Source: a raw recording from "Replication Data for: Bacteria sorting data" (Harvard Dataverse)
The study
Group A Streptococcus, a non-motile species, is carried by flow, left to right, through a deterministic lateral displacement device (device 1), a microfluidic pillar array that sorts particles by effective size. Strain, flow rate and whether the bacteria were alive are not recorded. No stimulus is recorded.

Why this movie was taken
It is one of many short clips and images of bacteria in the array, at the outlets and in batch. The authors cropped it to about two pillar rows and labelled it 'first Dc', probably the array section with the first critical diameter. Large fixed circles are pillars; small moving objects are inferred to be bacteria or clusters. Top: transmitted light, probably brightfield, with no fluorescent marker. Bottom: the same frames, lightly smoothed, with static background and pillar vibration subtracted; mid-grey is no change, dark and bright are optical contrast, and faint pillar outlines are artefacts. All 228 frames of the clip are shown. Frame interval, duration and µm per pixel are unknown (40X by file name; outlet videos from the same session ran at 150-200 frames/s). The source is JPEG-compressed, which limits fine detail.

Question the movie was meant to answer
What path do bacteria or clusters take relative to the pillar rows in this part of the array?

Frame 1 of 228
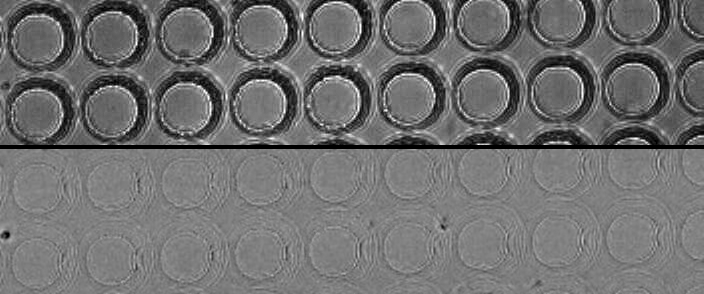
Group A Streptococcus cannot swim, so flow decides where each cell goes in this pillar array. The species consists of cocci, each slightly under a micrometre wide, which divide along one axis and often stay joined as chains. How completely the daughters separate therefore sets the size and shape of the object being sorted.

In deterministic lateral displacement generally, a particle below the critical diameter stays with its streamline and periodically slips between pillars into the neighbouring lane (zigzag mode). A larger one is pushed off its streamline at each pillar and follows the tilted row (bump mode). Chains complicate this, because their effective size depends on how they rotate and align near a pillar. The movie asks which path these bacteria take.

The suspension looks dilute here. A compact dark body, probably a cell or small cluster, sits in the lane between the two rows at the upstream end. A smaller one lies farther along that lane, near the gap after the sixth pillar, and fainter candidates lie nearby and in the lane below. Chain length is not resolved. The rows climb gently downstream, so a bumped object should climb with them, while a zigzagging one should drop across a row. One frame cannot show which, or whether any object is stuck.

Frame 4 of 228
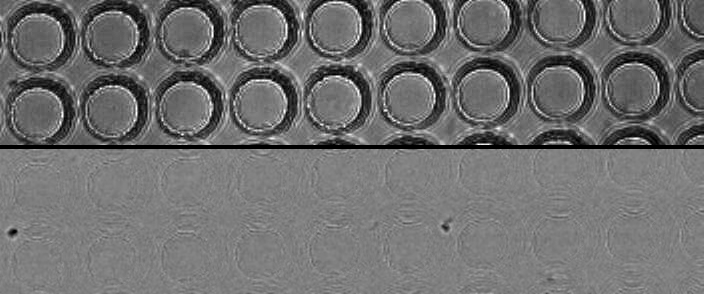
Flow is carrying the bacteria downstream at different speeds, which suggests these three at least are suspended rather than stuck. The compact upstream body moves steadily toward the first lower-row pillar and rises slightly along its upstream shoulder. It looks a little longer and tilted by the end, as a pair or short chain turning in shear might, but its individual cocci are not resolved.

The smaller body behind the sixth pillar advances only about half as far. It sits by the space between successive pillars of the same row, where fluid in such arrays is generally slower. The faint one in the lane below moves farthest as it enters a constriction between rows, where flow should speed up. Depth may also contribute, because flow slows near the floor and ceiling.

No body has crossed a row yet. The upstream rise fits either a streamline curving around the pillar or the start of a bump.

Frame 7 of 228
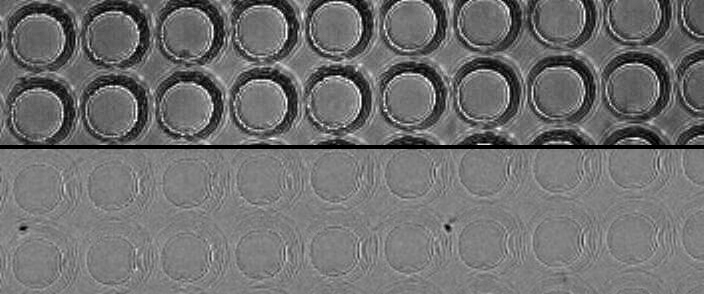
Flow is lifting the upstream bacterium, or short chain, over the shoulder of the first lower-row pillar and turning it as it goes. Its tilted long axis flattens toward the flow direction as it nears the gap between rows. Shear and the converging flow would do this to a pair or short chain, and in other lateral displacement work such alignment brings a chain's effective size closer to its width. It is already speeding up, covering about half as much again as in the previous interval, because the fluid carrying it is being squeezed toward the gap. There is no sign of sticking, but it has not yet passed the pillar crest, so bump and zigzag remain open.

The body behind the sixth pillar barely advances and settles slightly toward the space between the sixth and seventh pillars. Slow fluid there probably explains the delay, though brief wall contact is possible. This could be the first step of a zigzag, but the shift is too small to call. The faint body below moves faster than the upstream one as it passes through its own constriction.

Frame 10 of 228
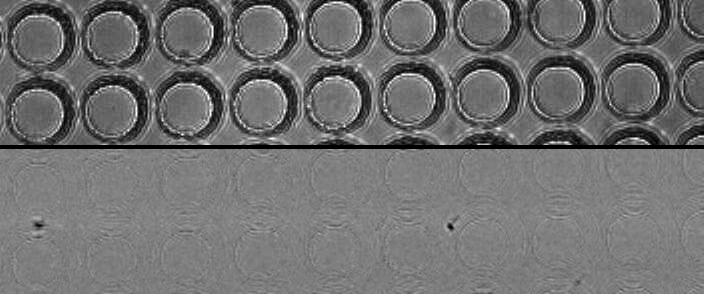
The constriction between the rows keeps accelerating the upstream bacterium or short chain. Its forward step grows by about half over the previous interval as it reaches the crest of the first lower-row pillar, as expected when the same fluid volume squeezes through a narrower gap. Its rise levels off, and its long axis now lies roughly along the flow, consistent with shear alignment. The bands around it are probably optical effects of the nearby pillar edges, not extra cocci. What follows the crest will decide its path: dropping behind this pillar means zigzag, clearing the next means bump.

The body behind the sixth pillar still creeps forward, more slowly than the other two, but its earlier settling has not continued, which weakens the hint of a zigzag. A faint extension persists on its downstream side, perhaps a second cell or a chain end.

The faint body below passes its own constriction and dips slightly, which a streamline curving behind a pillar could equally produce. No row crossing is visible yet.

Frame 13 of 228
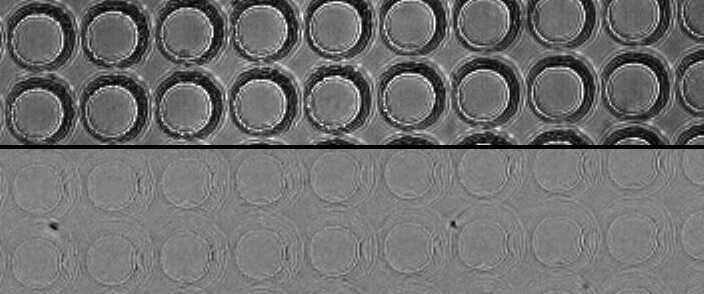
Having cleared the crest of the first lower-row pillar, the upstream bacterium or short chain now follows flow that widens into the space behind it. It keeps an even forward pace, but its path bends from level to slightly downward. Its long axis tips the same way, leading end down, the reverse of its tilt on the climb. A short chain kept aligned by shear with a curving streamline would do this. The dip is still small, so the second pillar will decide between zigzag and bump.

The body behind the sixth pillar creeps forward and now rises a little toward the upstream shoulder of the seventh. This further weakens the zigzag hint, though it remains far slower than the upstream body, probably because it lies in slow fluid near a pillar or a channel wall.

The faint body below drops more steeply as it leaves its constriction, heading toward the space between two pillars of the next row down. It is the best zigzag candidate so far, but it is close to leaving view and has not visibly crossed.

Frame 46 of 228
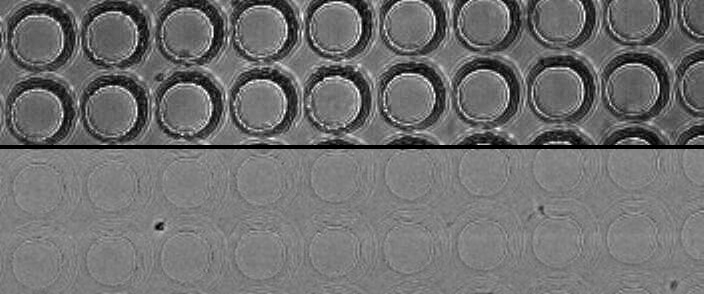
Shear turns the upstream bacterium or short chain end over end while flow carries it past the second lower-row pillar to the third's upstream shoulder. Leaving the first crest it tips leading end down, stands across the flow in the open space, and is leading end up again at the second pillar: a forward roll of about half a turn. Fluid moving faster away from the lower pillar than beside it would roll it this way. Behind the second pillar it looks compact, and no such turn is resolved.

The body formerly behind the sixth pillar clears the seventh and climbs toward the eighth. Its faint extension, ahead of the dark end at first, now trails behind and below it, so this too is a two-part object, probably a chain, that has turned over. It lags only modestly, so its earlier crawl was probably slow fluid, not adhesion. A fainter body follows it past the sixth pillar, and the faint body in the lane below clears another pillar. None crosses.

This fits bumping but does not prove it: the rows climb by about one twenty-fourth of the pillar spacing per pillar, so if flow runs level, even a zigzagging cell would cross only about once in two dozen pillars.

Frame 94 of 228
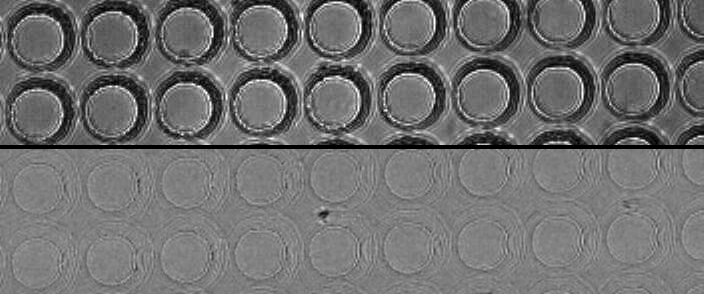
Flow keeps the bacteria in their lane, passing one pillar after another without dropping across the lower row. The upstream cell or short chain advances about two pillar spacings, from the third pillar's shoulder to the fifth's. Behind the fourth pillar it slows to about half its crest speed and again rolls forward by about half a turn, standing across the flow before its leading end lifts toward the fifth constriction, where it roughly doubles its pace. It looks compact in open fluid, which favours a pair or small cluster over a long chain.

The two-part body clears the eighth pillar, then settles into the space between the eighth and ninth and almost stops there, around frames 65 to 82. It turns over as it enters: the fainter part swings from behind, over the top, to the front, and the dark end is left low and trailing. Flow then draws it out to the ninth crest. It covers only about three-fifths of the main body's distance, because near-pillar fluid is slow, not because it stuck.

The first faint body below left view near frame 58; a second, slower one follows it. In the main lane, one faint body passes the seventh pillar and another lags behind the main body. None crosses. Four pillars passed fits bumping, but is too few to exclude a long zigzag.

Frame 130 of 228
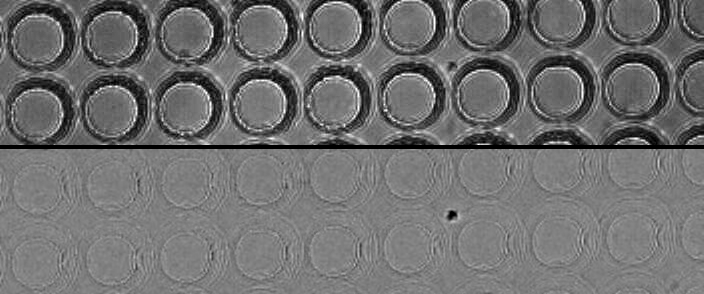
Flow has carried the main bacterium, probably a pair or small cluster, over the fifth and sixth lower-row pillars without a crossing. It moves fastest near the sixth crest, then slows to less than half that pace and dips slightly as the flow widens toward the seventh. Suspended cells do this when the same fluid volume spreads into a broader space. In open fluid its outline becomes compact and faintly two-lobed, supporting a pair or small cluster, though cocci remain unresolved.

At the sixth crest it passes close to midway between the rows rather than visibly hugging the lower pillar, although edge optics hide the true walls. Its height above the pillar is the same there as at the first five crests, to within about half a percent of the pillar spacing. Level flow should by now have brought it measurably closer to the lower pillar, so it is being held relative to the row, which favours bumping.

The two-part body cleared the ninth pillar and left view near frame 122 without crossing, so its fading at the crest was not arrest. Fainter bodies follow in the same lane, one of them past the eighth pillar, and another creeps through the lane below, probably in slow near-pillar or near-wall fluid.

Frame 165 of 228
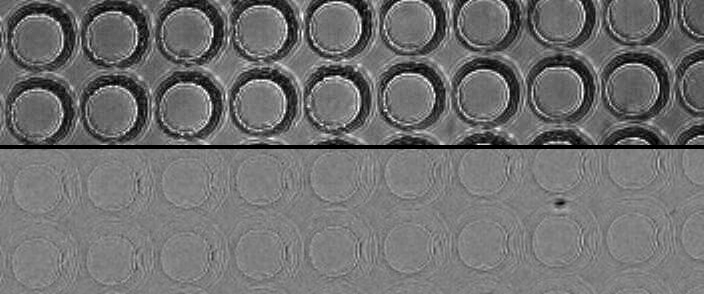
Converging flow draws the main bacterium, probably a pair or small cluster, through the eighth constriction after carrying it over the seventh pillar, still with no row crossing. Its pace rises about two and a half times between the open space and the eighth crest, as fluid squeezes between the rows. On the way it rolls forward through about half a turn: it lies along the flow over the seventh pillar, tips leading end down, stands across the flow in the open space, then comes up leading end first and lies flat again at the eighth crest. The same roll occurred behind the first and fourth pillars. Slower fluid beside the lower pillar than farther from it would turn a slightly elongated object this way, although pillar-edge optics blur its outline in the gaps.

At the crest the bacterium again sits close to midway between the rows. If it merely followed level flow, it should enter each successive gap slightly closer to the lower pillar. No such drift appears across eight crests, over which the row climbs by about a third of a pillar spacing. That favours bumping over a long-period zigzag, provided the flow really runs level, and repeated acceleration without arrest argues against adhesion.

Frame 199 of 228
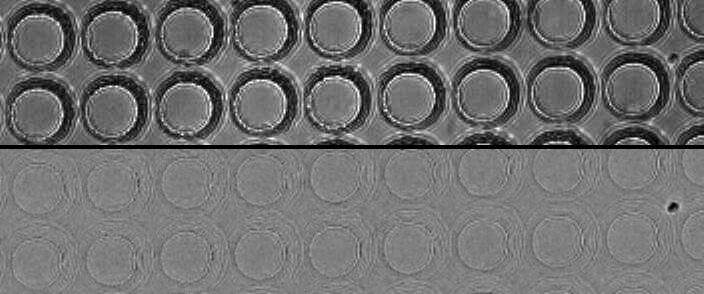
Flow has carried the main bacterium, probably a pair or small cluster, over the ninth lower-row pillar and into the space behind it, completing nine passages without a row crossing. It slows to less than half its crest speed as the fluid spreads, and its path dips slightly and then nearly levels. It lies along the flow in the gap, rounds up at the exit, then shows a two-lobed outline with the leading end raised. That suggests a short object turning in changing shear, although refocusing away from the pillar edges could contribute.

The bacterium has risen with the row at every crest, and its height above the pillar has stayed constant to about half a percent of the pillar spacing over all nine. Level flow would move it only slightly per gap, but over eight spacings the shift should reach roughly a quarter of the gap. Its absence makes a zigzag unlikely unless the flow itself runs along the row. Its position near mid-gap remains odd for a small bumped object; the true gap may be narrower than it looks.

The faint body ahead of it has cleared the ninth pillar and left view without crossing. A faint, elongated body far behind lingers in the slow space between the fifth and sixth pillars.

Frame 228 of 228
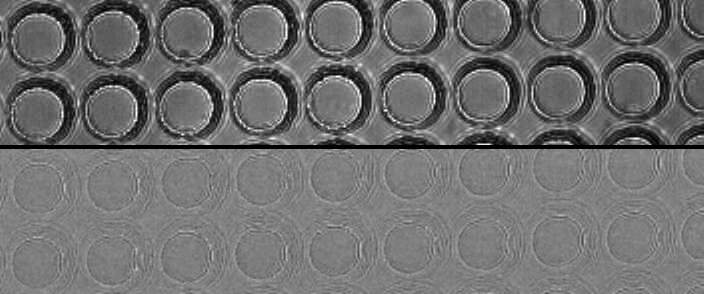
Flow has carried the main bacterium, likely a pair or small cluster, out of view as it climbs toward the tenth pillar; it was last seen near frame 209, still in its lane. The array is not empty, however. A faint, elongated body several times longer than the main one, probably an out-of-focus chain, leaves the space behind the fifth pillar and passes over the sixth. It appears bent as it rounds the sixth pillar's upstream shoulder and lies along the flow near the crest, as a flexible chain drawn into faster fluid would, although pillar-edge optics may exaggerate the curve. It is still moving and still in the lane at the end.

The suspension is dilute, but the main bacterium overtook slower bodies in its lane, so neighbours cannot be ruled out as an influence. The tracked bodies left no visible residue on the pillars they passed, so there is no sign that they adhered. A few faint fixed marks persist beside pillars; these could be stuck cells, debris or pillar defects, and background subtraction would hide any cell that never moved.

Overall, the main bacterium followed the rising row past nine pillars at a constant height and never crossed. That favours bumping. The flow direction and true gap width, or the outlet position, would be needed to confirm it.

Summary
Group A Streptococcus cannot swim, so flow carries the cells through the array, and their size and shape should affect which lane they keep. At frame 1 a compact body, probably a pair or small cluster, enters between two rows with a smaller, two-part one ahead. The main body reaches the first crest near frame 11 and the eighth near frame 165, has passed nine pillars by frame 199, and leaves near frame 209. It takes about 22 frames per pillar, speeding up about twofold or more in each constriction and slowing and dipping as the fluid widens. Behind the first, fourth and seventh pillars it rolls forward by about half a turn. The two-part body turns over too, lingers between the eighth and ninth pillars (frames 65 to 82) and leaves near frame 122. Fainter, slower bodies pass in the same lane, and one is still moving at frame 228. In the lane below, one faint body leaves near frame 58 and a second creeps along until about frame 157. No tracked body visibly adhered or crossed a row.

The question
This movie answers the question largely for the main body. It follows its tilted row past nine pillars without crossing, and at every crest its height above the pillar is the same to about half a percent of the pillar spacing. The row tilt implies a crossing about once in 24 pillars, so the lack of a crossing alone proves little, but level flow over eight spacings should shift a passive cell by roughly a quarter of the gap. The pillar columns stand nearly upright, which fits level flow. This favours bump mode, and the authors' own label, "displaced", agrees. The other bodies also kept their lanes, but their tracks are too short or faint to assign a mode. Flow direction, strain, viability, true size and gap width are unknown; tracer beads, longer tracks or outlet positions would confirm it.

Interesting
First, the main body is held at a constant height yet passes close to midway between the rows. In other arrays the critical diameter follows about 1.4 times the gap times the tilt to the power 0.48 (PMC8951003), or about three-tenths of the gap here, so a bumped sphere near that limit should pass nearer the pillar. The real gap may be narrower than the optics suggest, or the flow may run along the row. Confidence is moderate; tracer beads and measured pillar walls would test it.

Second, the two-part body and, after some pillars, the main body roll forward about half a turn, so their effective size probably varies along the array instead of being fixed by alignment. The sense of the roll suits fluid that is slower beside the lower pillar. Confidence is moderate for the turning and low for its effect on sorting. Faster, higher-magnification imaging with a wall stain would test it, comparing dispersed cocci with chains.

Third, the faint object behind the seventh pillar around frames 80–90 is a slow body followed from frame 1; it dips there, clears the eighth and ninth pillars and leaves near frame 185, so it is not a zigzag within this view. Another faint body is elongated and appears bent over the sixth pillar near frames 205 to 220, possibly a flexible chain. Confidence is low, because it is out of focus; depth-resolved imaging would help.

